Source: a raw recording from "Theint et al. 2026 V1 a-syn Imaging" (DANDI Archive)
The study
Lewy body dementias involve alpha-synuclein aggregates in cortical neurons and impaired visual perception. Thy1-jRGECO1a mice were injected in primary visual cortex (V1) with alpha-synuclein pre-formed fibrils, which seed aggregates, or a control solution, then imaged awake through a cranial window over the following months.

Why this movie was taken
It is one of many recordings, of spontaneous activity or of responses to drifting gratings, collected to compare neuronal activity between treatments and over time. Here the mouse is awake, head-fixed, facing a black screen, 5 months after injection; the file does not say which injection it got. Upper layers of V1 are imaged. jRGECO1a is a red calcium indicator that brightens in neurons and their processes when they fire; it does not report aggregates. Left: fluorescence. Right: rise above baseline (dF/F, each pixel's 30th percentile in this clip; black 0%, white +72%); faint flickering grain is photon noise. The excerpt is raw frames 195-794 of 3000, at 10 Hz, 4 averaged per movie frame (0.4 s), 0-59.6 s. Pixels 1.1 µm. Frames were rigidly aligned; motion in depth remains. Smoothing and averaging limit fine detail and fast events.

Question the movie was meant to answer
What spontaneous activity occurs in this V1 field without visual stimulation, which cells or processes take part, and when?

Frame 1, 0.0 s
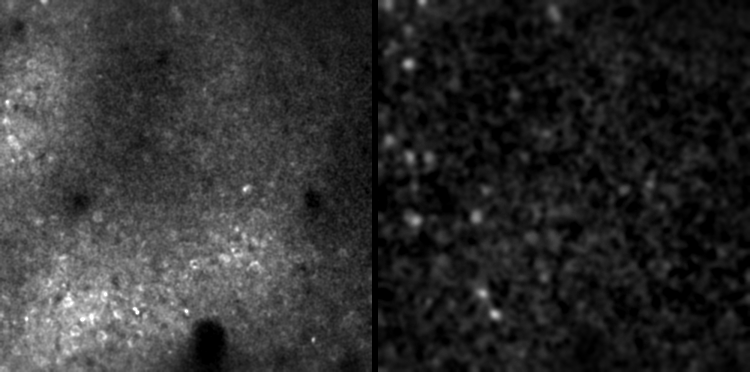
This is a sheet of upper-layer visual cortex in an awake mouse. Thy1 drives jRGECO1a mainly in excitatory pyramidal neurons, whose cell bodies lie in a felt of dendrites and axons, the neuropil. When a neuron spikes, voltage-gated channels admit calcium; the indicator binds it and brightens, then dims over hundreds of milliseconds as calcium is cleared. Many cell bodies appear as small rings, because the indicator is largely kept out of the nucleus. They are clearest in two patches, while the dark, blunt-ended gap and smaller round voids are probably blood vessels, which carry no indicator and shade the tissue below.

With only a black screen ahead, firing should come mostly from recurrent cortical input, ongoing thalamic drive and arousal or movement signals. In other work, alpha-synuclein aggregates disturb synapses and excitability, but this clip alone cannot reveal the treatment.

At the start, the network is sparsely active. About ten compact sites, mostly in the left half of the field, stand above their own baselines, including a neighbouring pair in the lower cell-rich patch. Their size suits cell bodies or thick dendrites blurred by smoothing. Most of the other neurons and the neuropil are near baseline, so no field-wide event is under way. Whether these sites have just fired or are already decaying cannot be told yet.

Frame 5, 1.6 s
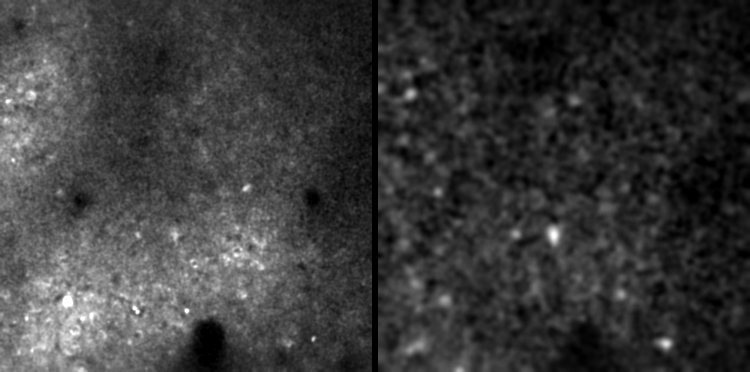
The network keeps firing sparsely and asynchronously, with different neurons taking brief turns. Most sites active at the start fade within 0.4 s, including the pair in the lower cell-rich patch, so they were probably already in the decay of earlier firing. Single cells then follow: one in the left patch at 0.4 s and one in the central patch at 0.8 s, each near baseline in the next frame. In visual cortex of Thy1-jRGECO1a lines the signal halves in about 0.11-0.18 s [PMC6181368], so a transient confined to one frame is what one or a few spikes should give. A second left-patch neuron climbs from 0.8 to 1.6 s, which therefore needs repeated spiking. A cell to the right of the large vessel brightens at 1.2 s and stays up, while a mid-field cell peaks now near the top of the dF/F scale.

From 1.2 s the neuropil also lifts, to about 11-12% on average and 15% in the lower left. Bright bodies whose fluorescence does not follow calcium keep their brightness, so shared synaptic and axonal input, perhaps with rising arousal, is likely, although a small depth shift could add to it. Only about six cell bodies are raised, so this is not a population event.

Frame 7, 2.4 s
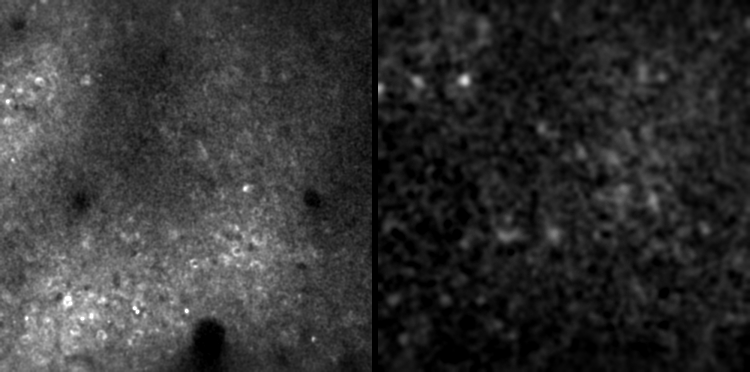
The network stays sparse, and its best-supported event is one neuron recovering. The mid-field cell that peaked at 1.6 s is almost as bright at 2.0 s and has lost nearly half of that by 2.4 s, in the same place. That is slower than calcium unbinding from the indicator, so the cell probably kept spiking through 2.0 s and then stopped. The cell right of the large vessel is already much dimmer at 2.0 s, and the neuropil lift has fallen by almost half, to about 7%, so that lift was not building toward a population event.

At 2.4 s a cell at the right edge of the left patch brightens with a weaker neighbour inside the patch, possibly through shared local input. The upper-right neuropil also rises, to about 13%, while the lower-left falls to about 4%. Cell rings sharpen in the lower patch and a bright body there loses its filled appearance, so the brain may have shifted slightly in depth, perhaps with a movement. The regional contrast may partly reflect that shift; the new cells are better candidates for firing, since bodies about 10 µm wide change little with a few microns of depth [PMC7318612].

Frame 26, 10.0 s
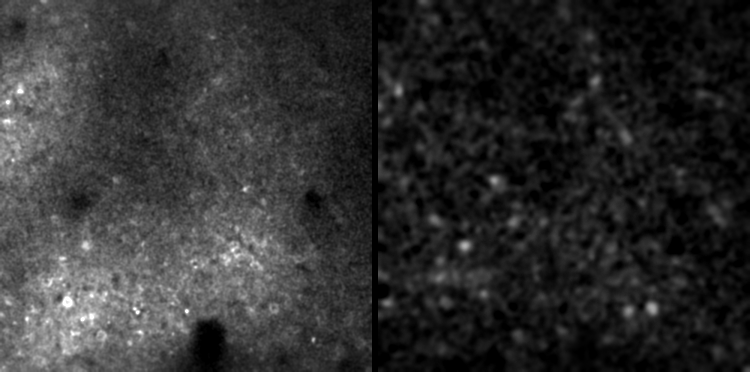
The network shows several strong single-cell bursts and one broad neuropil lift, with near-silence between. At 2.8 s two separated cells reach or approach the top of the dF/F scale, one at the lower-left edge of the central patch and one well to its right, and about nine sites are raised. At 3.2 s left-patch and lower-right cells follow, and the neuropil peaks at about 14%. Cell outlines then change across the field, most at about 3.6 s, so the brain shifted in depth just after the lift. The mouse probably moved, and arousal-related input could have driven the neuropil and these cells. Activity falls to near-silence by 4.4-4.8 s.

At 7.6 s two other cells fire, one beside the left-hand round void and one in mid-field; the latter was already up at 6.4 s. At 8.4 s they are replaced by a left-patch cell and a cell above the lower cell-rich patch, which reach the top of the scale together and hold through 8.8 s, conspicuous in raw fluorescence. Both dim by 9.2 s and are still somewhat raised at 10.0 s, which needs further spiking because the indicator decays within a fraction of a second. Their shared onset could reflect common input or chance. Right of the large vessel, one cell is raised by 8.8 s and a close neighbour joins it by 10.0 s.

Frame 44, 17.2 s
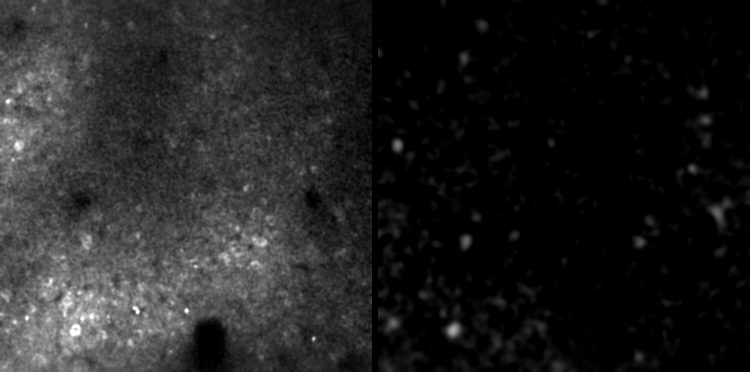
Two neurons burst repeatedly, and the interval then ends with the broadest recruitment since 2.8 s. The cell above the lower cell-rich patch that fired hard at 8.4-8.8 s is quiet at 11.2-12.4 s, climbs from 13.2 s, reaches the top of the scale at 13.6 s and is near baseline by 14.4 s. The left-patch cell that fired with it at 8.4 s is strongly active again at 12.0 s and from 13.2 s to a peak at 14.0 s. Their repeated overlap favours shared input or similar excitability; whether aggregates contribute cannot be told. A cell at the lower left also fires from 10.4 to 11.2 s.

A cell on the left margin rises at 14.8 s and again at 16.0 s. The neuropil then builds to about 10%, and 16% in the lower left, by 16.4 s, when about ten separated sites are raised. A cell at the right of the central patch nears the top of the scale, as does one at or just above the site of the repeated burster. The tissue pattern changes over these same seconds, so the brain moved, probably with the mouse. Movement-linked arousal could recruit the cells, while the shift blurs which neighbour is which.

By 17.2 s the neuropil is below baseline. The tissue is settling back by then, so the ring-shaped lower-patch cell and the streak beside the right-hand void may partly have come into focus.

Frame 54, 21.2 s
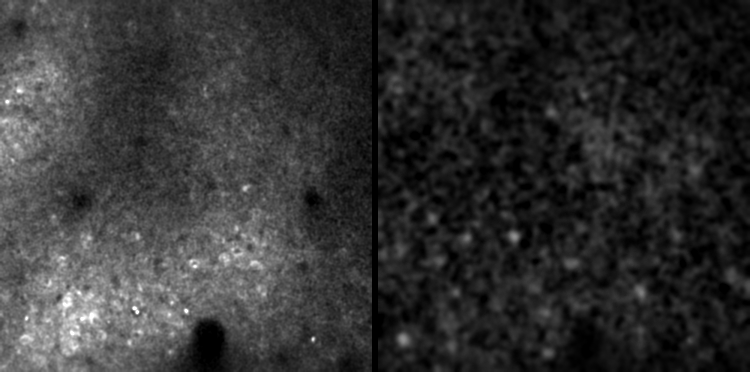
The network moves from a genuine lull into a few strong, separate bursts. At 17.6 to 18.4 s the neuropil sits about 4-7% below its usual level across the whole field while cell outlines and the bright, calcium-insensitive bodies are unchanged, so low network drive is likelier than a change of focus. Only a few cells stand out, including one above the lower patch that stays raised from 17.2 s, probably through repeated spiking.

At 18.8 s the neuropil recovers to about 5% and one cell above and to the right of the large vessel climbs to the top of the scale by 19.2 s as a distinct ring. It has halved at 19.6 s and is near baseline by 20.0 s. An upper mid-field cell fires alongside it. Participation then changes: a loose cluster in the lower patch is raised at 20.0 s, then a mid-field cell and a close pair below the central patch at 20.4 s. Six or so sites are active at once, fewer than at 16.4 s. Shared input, perhaps with arousal, could raise excitability and let different cells fire in turn. The lower-patch ring cell from 17.2 s is raised again at 19.2 and 20.0 s, so firing now looks likelier than focus alone.

At 21.2 s the neuropil lifts again, to about 8%, most in the upper field, but almost no cell body fires strongly. This fits diffuse synaptic or axonal input that is too weak to make these cells spike.

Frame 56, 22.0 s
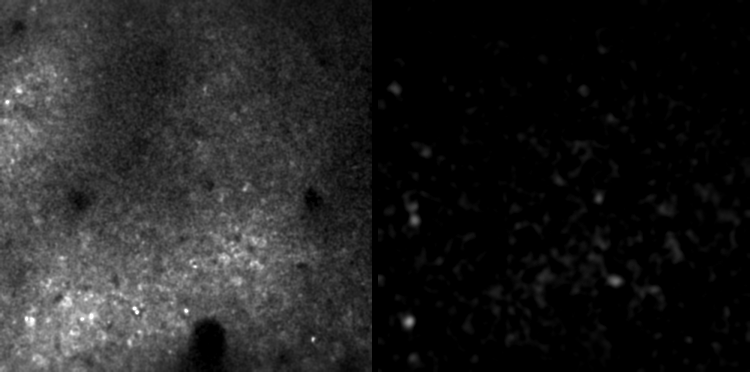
The network drops from a weak, broad lift to near-silence. The neuropil falls from about 8% to 2% by 21.6 s and to about 4% below baseline by 22.0 s, evenly across the field. Cell outlines, the vessel and the bright bodies that do not follow calcium stay as they were, so the brain held its depth and the fall most likely marks waning synaptic and axonal drive. Cell rings look fainter because their own calcium signal is lower.

A mid-field cell raised at 21.2 s is near baseline by 21.6 s, consistent with a brief discharge. One cell right of the large vessel stays up through 21.6 s, with a close neighbour joining it weakly, and both are down by 22.0 s.

Against this fall, a body at the lower patch's left edge climbs at each step from 21.2 to 22.0 s. A steady rise while the surroundings dim points to increasing spiking in that one neuron. A pair beside the left-hand void is faintly raised at 21.6 and 22.0 s and may also be firing.

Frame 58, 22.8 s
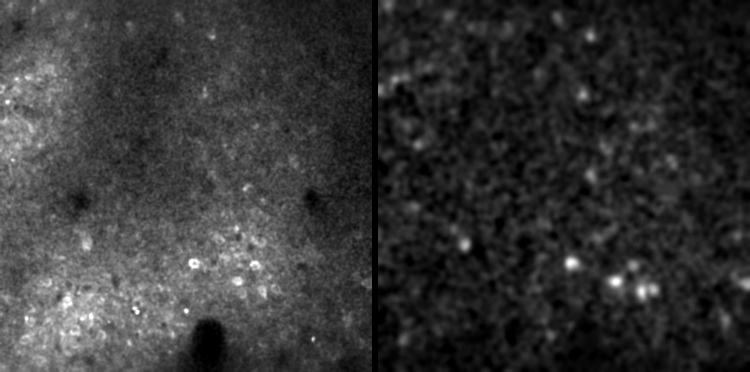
A local group of neurons now becomes active together, the clearest clustered firing so far. At 22.4 s about six cell bodies in and just below the central patch rise within 0.4 s, one of them already faintly up at 22.0 s. The surrounding cell outlines do not change, and the neuropil is only about 3% up, so this is firing in a small group rather than tissue coming into focus.

The cells then diverge. The upper member has lost about half its signal by 22.8 s, the left one climbs toward the top of the scale, the lower one stays high, and one of a close pair strengthens. Shared thalamic or recurrent input could start the cells together, with cell-specific spiking setting how long each stays up. The body at the lower patch's left edge also peaks at 22.4 s and then drops, so some distant firing overlaps with the group.

Two mid-field cells raised at 22.4 s fade by 22.8 s, as a body below the left-hand void brightens. The neuropil lifts to about 9% across the field by 22.8 s, after the group has begun to fire, so a general rise in input did not visibly precede it.

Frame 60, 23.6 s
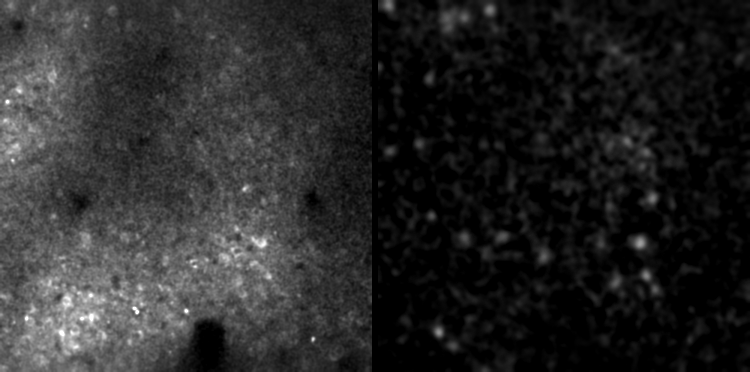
The clustered activity ends quickly and a different neuron takes over. By 23.2 s the left, lower and paired cells of the group below the central patch have all dimmed sharply. jRGECO1a in Thy1 lines halves in about 0.11-0.18 s [PMC6181368], so a loss of half or more in 0.4 s is what clearance gives once spiking stops. The joint drop therefore suggests the cells stopped firing at about the same time, which supports a shared input to the group.

A cell on the right of the central patch, near baseline at 22.8 s, reaches the top of the scale at 23.2 s as its neighbours fall. It stands out in raw fluorescence too, then loses nearly half its signal by 23.6 s, in place. Because the surrounding outlines are unchanged, this is a new burst rather than a change of gain or focus.

A lower-patch cell raised at 23.2 s persists to 23.6 s, a good candidate for continued spiking. By then the neuropil is back near baseline over most of the field. A few weak spots in the upper left could be low-rate firing or noise.

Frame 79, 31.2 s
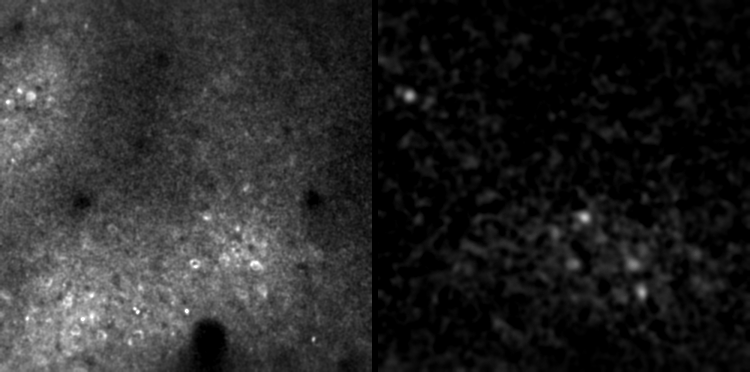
A few neurons in and near the central patch carry most of the strong firing, and several fire more than once. At 25.6 s the lower member of the group that fired at 22.4 s is active again. At 27.2 s that group's upper member reaches the top of the dF/F scale while the neuropil stays just below baseline, and it is near baseline by 27.6 s, as expected for a short burst and this fast indicator. It bursts again at 30.4 s, almost as strongly, so this neuron has now fired three times in eight seconds. Local recurrent input or high intrinsic excitability could explain the repetition.

A neighbour to its lower right is raised at 27.2 s, faintly at 30.0 and 30.4 s, and again at 31.2 s. A left-patch cell joins at 27.2 s, peaks at 28.4 s and returns at 31.2 s. These cells overlap without matching, which favours cell-specific firing on a partly shared input.

The neuropil is near baseline or below at 26.0-27.6 s and lifts to about 8% at 29.2 s, when about six sites are active, then falls away. At 28.8 s one mid-field cell stands out, at the same place as the cell that peaked at 1.6 s. By 31.2 s two more central-patch cells rise with a weak local lift of neuropil. Cell outlines stay stable, so local recurrent input is a better explanation than refocusing.

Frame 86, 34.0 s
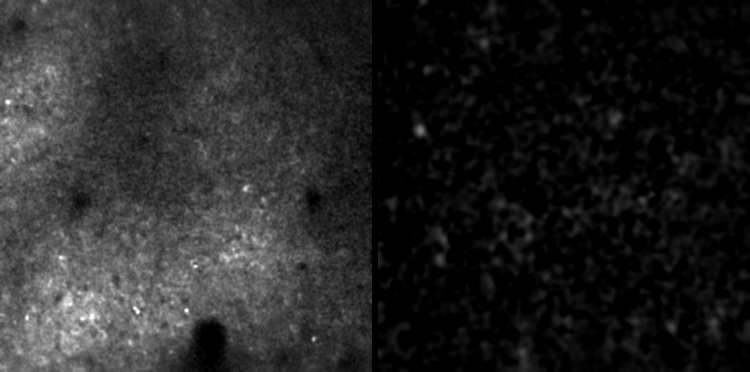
The network stays sparse, with strong firing passing among widely separated neurons and one deep, brief lull. The central-patch activity fades by 32.0 s, as a body at the lower edge of the field brightens and is gone by 32.4 s. At 32.4 s the neuropil is about 10% below its usual level across the field, with no cell raised. The bright bodies that do not follow calcium keep their brightness, so this looks like a real pause in network drive.

The network recovers within 0.4 s. At 32.8 s a cell just left of the large vessel reaches the top of the dF/F scale, the neuropil lifts to about 6%, and a right-hand central-patch cell and a mid-field cell rise weakly. The cell by the vessel stays near the top at 33.2 s while the neuropil falls, which needs continued spiking. Its near-complete loss by 33.6 s is what this indicator gives once spiking stops, because in Thy1 lines its signal halves in about 0.11-0.18 s [PMC6181368]. Only the mid-field cell remains weakly raised at 33.2 s.

Left-patch cells rise at 33.6 s, one persisting to 34.0 s. The rest is then nearly silent, with cell outlines little changed, so most neurons here are probably not firing.

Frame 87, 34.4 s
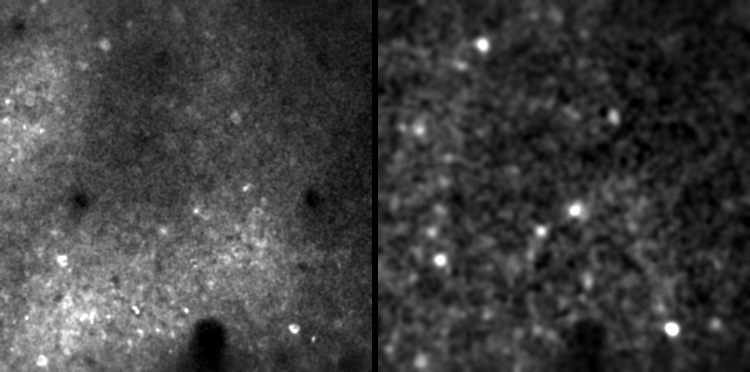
The network jumps from near-silence to its most strongly synchronous recruitment so far, although most neurons still do not join. Within 0.4 s, widely separated cells reach or approach the top of the dF/F scale: one at the upper left, one above the lower patch, a mid-field pair and one right of the large vessel. Several stand out as bright bodies in raw fluorescence, so near-simultaneous bursts are likely. The cell above the lower patch was already faintly up at 34.0 s, while the left-patch cell strengthens. About a dozen sites are active at once, against a usual three.

The neuropil jumps from baseline to about 14%, most in the left half, while the large vessel stays dark; a thin streak may be a dendrite or axon. The bright bodies that do not follow calcium do not brighten with it, so this is not a change of light or gain. Shared thalamic, recurrent or arousal-related input could depolarise many cells and bring only the most excitable to spike. Cell outlines in the central patch begin to change at the same moment, so the tissue is starting to move, probably because the mouse is. That points toward a movement- or arousal-linked event, and it could slightly exaggerate the synchrony.

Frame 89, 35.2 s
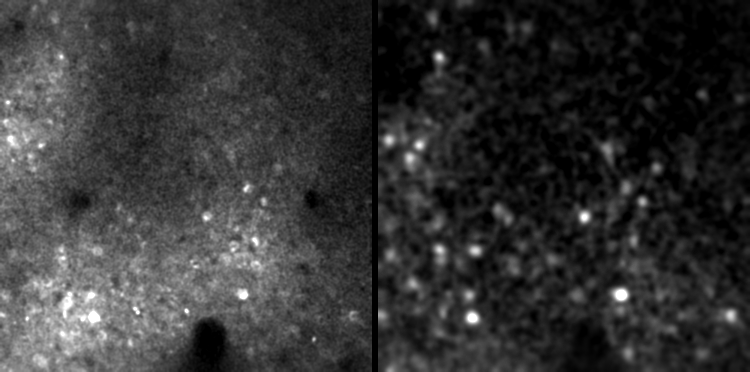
The synchronous recruitment broadens while its membership changes. About 14 to 16 separate sites are active at 34.8 and 35.2 s, the most so far, though still a small fraction of the neurons. The upper-left cell and the one right of the large vessel stay strongly raised at 34.8 s and are much dimmer by 35.2 s. Because the indicator falls faster than that, both probably kept spiking into the second frame. The cell above the lower patch also stays near the top at 34.8 s and then falls. Meanwhile a neuron closer to the large vessel's upper right and one in the lower patch rise from low levels to near or at the top of the scale by 34.8 s and hold at 35.2 s, conspicuous in raw fluorescence. Recurrent input from the first cells, or staggered shared drive, could link the two sets.

In mid-field, firing passes to a site about 11 µm away that was already active by itself at 31.2 s, so a neighbouring neuron taking over is likelier than one sliding process.

The neuropil holds at about 15% at 34.8 s and drops to 8% by 35.2 s, most in the upper field. The change in cell outlines is greatest at 35.2 s, after the neuropil has begun to fall, so displacement alone does not explain the lift. It may explain some of the left-patch bodies that stand out only then.

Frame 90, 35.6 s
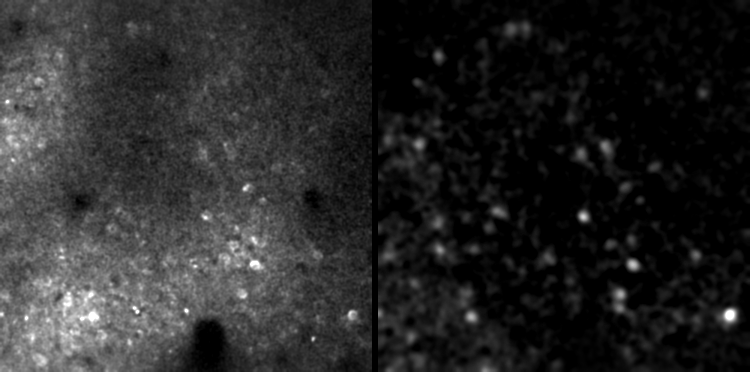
The second set of neurons is winding down as firing passes to others, so the synchronous recruitment now looks like a tail of staggered single-cell activity. The cell at the large vessel's upper right and the lower-patch cell both dim in place by about half, as expected when spiking slows or stops and calcium is cleared. The mid-field cell falls more slowly. Meanwhile a cell far to the right of the vessel, climbing since 34.8 s, reaches the top of the dF/F scale, and a central-patch cell that was faintly raised at 35.2 s becomes strongly active.

The neuropil falls from about 8% to 1%, so shared drive is probably waning. Cell outlines are at the same time returning toward their earlier pattern, so the brain is settling back in depth: the dimming cell by the vessel changes from a filled body to a ring, and the far-right riser gains a clear ring. Focus may therefore exaggerate some of the falls and rises. Two of the three left-patch bodies fade together, which supports the earlier suspicion that they had partly come into focus.

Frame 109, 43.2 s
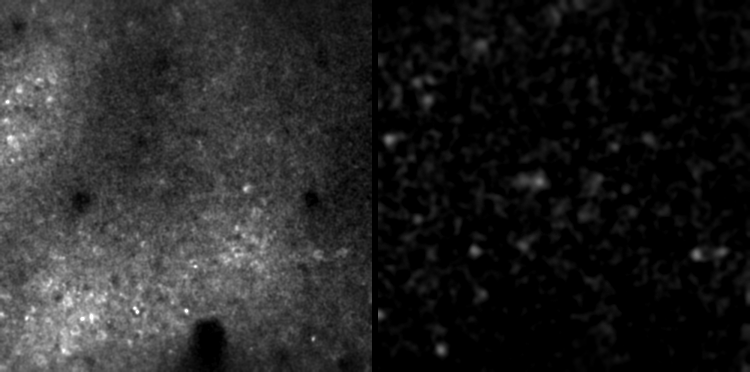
The network returns to sparse, staggered firing, with one quiet spell and one smaller coincidence. The lower-patch cell I described as winding down climbs back from 36.4 s and is strongly raised through 37.2 s, so it fired again, while the far-right cell dims in place. Another cell above the lower patch bursts at 36.8 s and a left-patch cell at 37.2 s.

At 38.0 s two touching central-patch bodies, conspicuous in raw fluorescence, are strongly raised, one at the top of the scale, while the neuropil stays near baseline; left-patch cells are active too. Local bursts, perhaps through shared recurrent input, are likely. Both bodies fall by half or more at 38.4 s, when the whole field drops 5-8% below baseline until 38.8 s, a genuine lull because cell outlines do not change.

The neuropil lifts weakly, to about 6%, at 40.0 and 40.8 s. A cell right of the central patch fires at 40.0 and 40.8 s. A left-patch cell is then at or near the top of the scale from 41.6 s to 42.4 s, which requires sustained spiking. At 42.0 s a cell beside and below the left-hand void and one farther right of the central patch burst with it, more than 150 µm away, so a shared input is plausible. All three decline by 43.2 s, and the field is quiet again.

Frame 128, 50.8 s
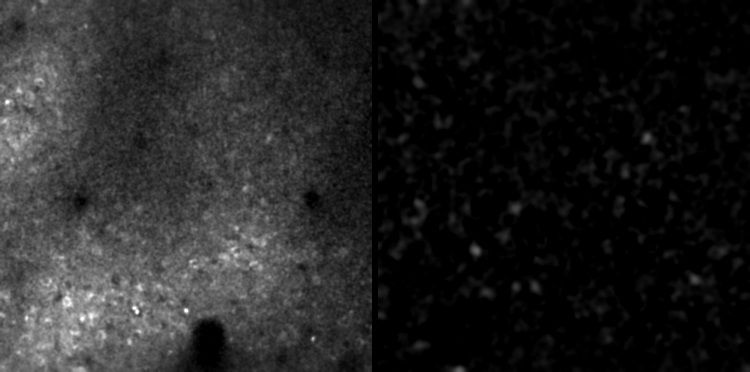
The network stays sparse, with strong firing passing between separate neurons across two lulls. A cell just left of the large vessel fires at 43.6 s, and a cell at the vessel's upper right at 44.4 s. The neuropil then lies about 4-8% below its usual level from 44.8 to 45.6 s with cell outlines unchanged, so network drive is probably low. Even so, the left-patch cell that fired for over a second at 41.6-42.4 s reaches the top of the scale at 45.2 s and fires again at 46.4 s, which shows that single cells can burst without a field-wide lift.

A lower-patch cell is up at 47.2 s with a neighbour, dims, and fires alone at 48.4 s, so it spikes twice rather than continuously. The strongest event is in the central patch, where one cell approaches the top of the scale at 47.6 s and is still high at 48.0 s while the neuropil sits below baseline.

The left-patch cell bursts once more from 49.2 to 49.6 s, and at 49.6 s the cell below the left-hand void joins it, as the same pair did at 42.0 s, over a neuropil lift of about 5%. The repeat makes a shared input more plausible than chance. Near-silence returns by 50.8 s, with a cell above the lower patch faintly raised where it was at 43.2 s.

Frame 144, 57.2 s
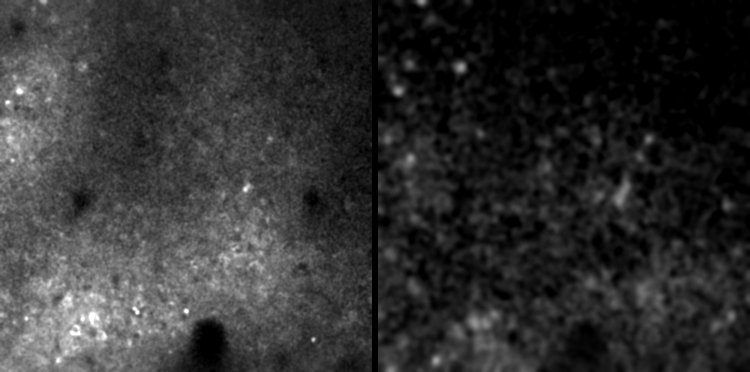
The network gives one strong, brief burst with weaker company, falls nearly silent, then ends with a broad lift. At 51.6 s two cells right of the large vessel rise. At 52.0 s a cell to the lower right of the left-hand void nears the top of the dF/F scale; it is a neighbour of the cell faintly raised at 50.8 s, not the same one. A lower-patch and a left-patch cell rise moderately with it, over a neuropil lift of only about 3%, so shared input may have reached a few cells. All are near or below baseline by 52.8 s, and from 54.0 to 54.4 s almost nothing is active although cell outlines stay the same, so a real lull is likely.

At 54.8 s a small set fires: the left-patch cell that burst at 42.0, 45.2 and 49.2 s, a cell at the left edge, one in the upper mid-field and one right of the central patch. The left-patch cell is still weakly up at 55.2 s. Another at the right edge of that patch rises from 56.4 s and is raised at 57.2 s.

By 57.2 s the neuropil is up about 10% in the lower field and little in the upper right. The tissue pattern has been changing since 56.4 s, so the brain is moving, as in the other broad lifts. Movement-linked arousal and a depth shift may both contribute. The elongated mid-field site may be a process or two adjoining bodies.

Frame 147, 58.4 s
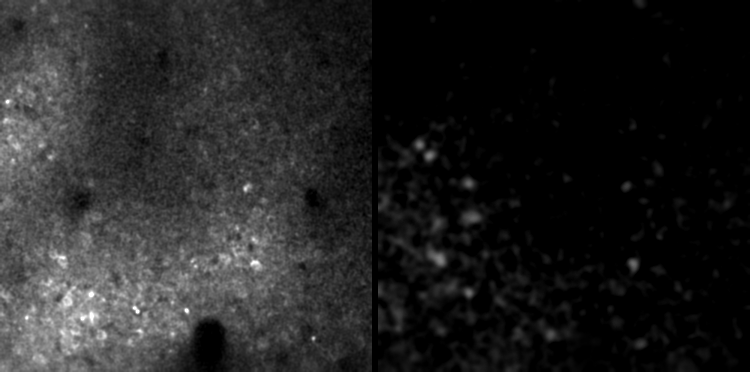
The broad lift peaks and collapses, and several neurons fire within it. At 57.6 s the neuropil averages about 7%, and 12% in the lower left, and rises even in the upper field that was dark before, while the elongated mid-field site fades. Lower-patch cells are still raised, and a cell at the lower edge of the left patch reaches its peak. By 58.0 s a cell below the left-hand void goes from near baseline to the top of the dF/F scale, and it is conspicuous in raw fluorescence. One lower-patch cell and one just left of the large vessel peak with it. By 58.4 s all of these have dimmed sharply, as expected within 0.4 s for this indicator once spiking stops, leaving the first cell's touching lower-right neighbour slightly the brighter of the two. The pair may share local input, but a moving focal plane could also shift brightness from one body to the other.

One left-patch cell stays up from 57.6 to 58.0 s and is fading at 58.4 s. The final loss of neuropil signal, to about 4% below baseline on average, is least in the lower left, where some drive may persist. The tissue is settling back from its displacement over the same frames, which may exaggerate the collapse. A central-patch cell stays weakly raised against it, making low-rate firing plausible there.

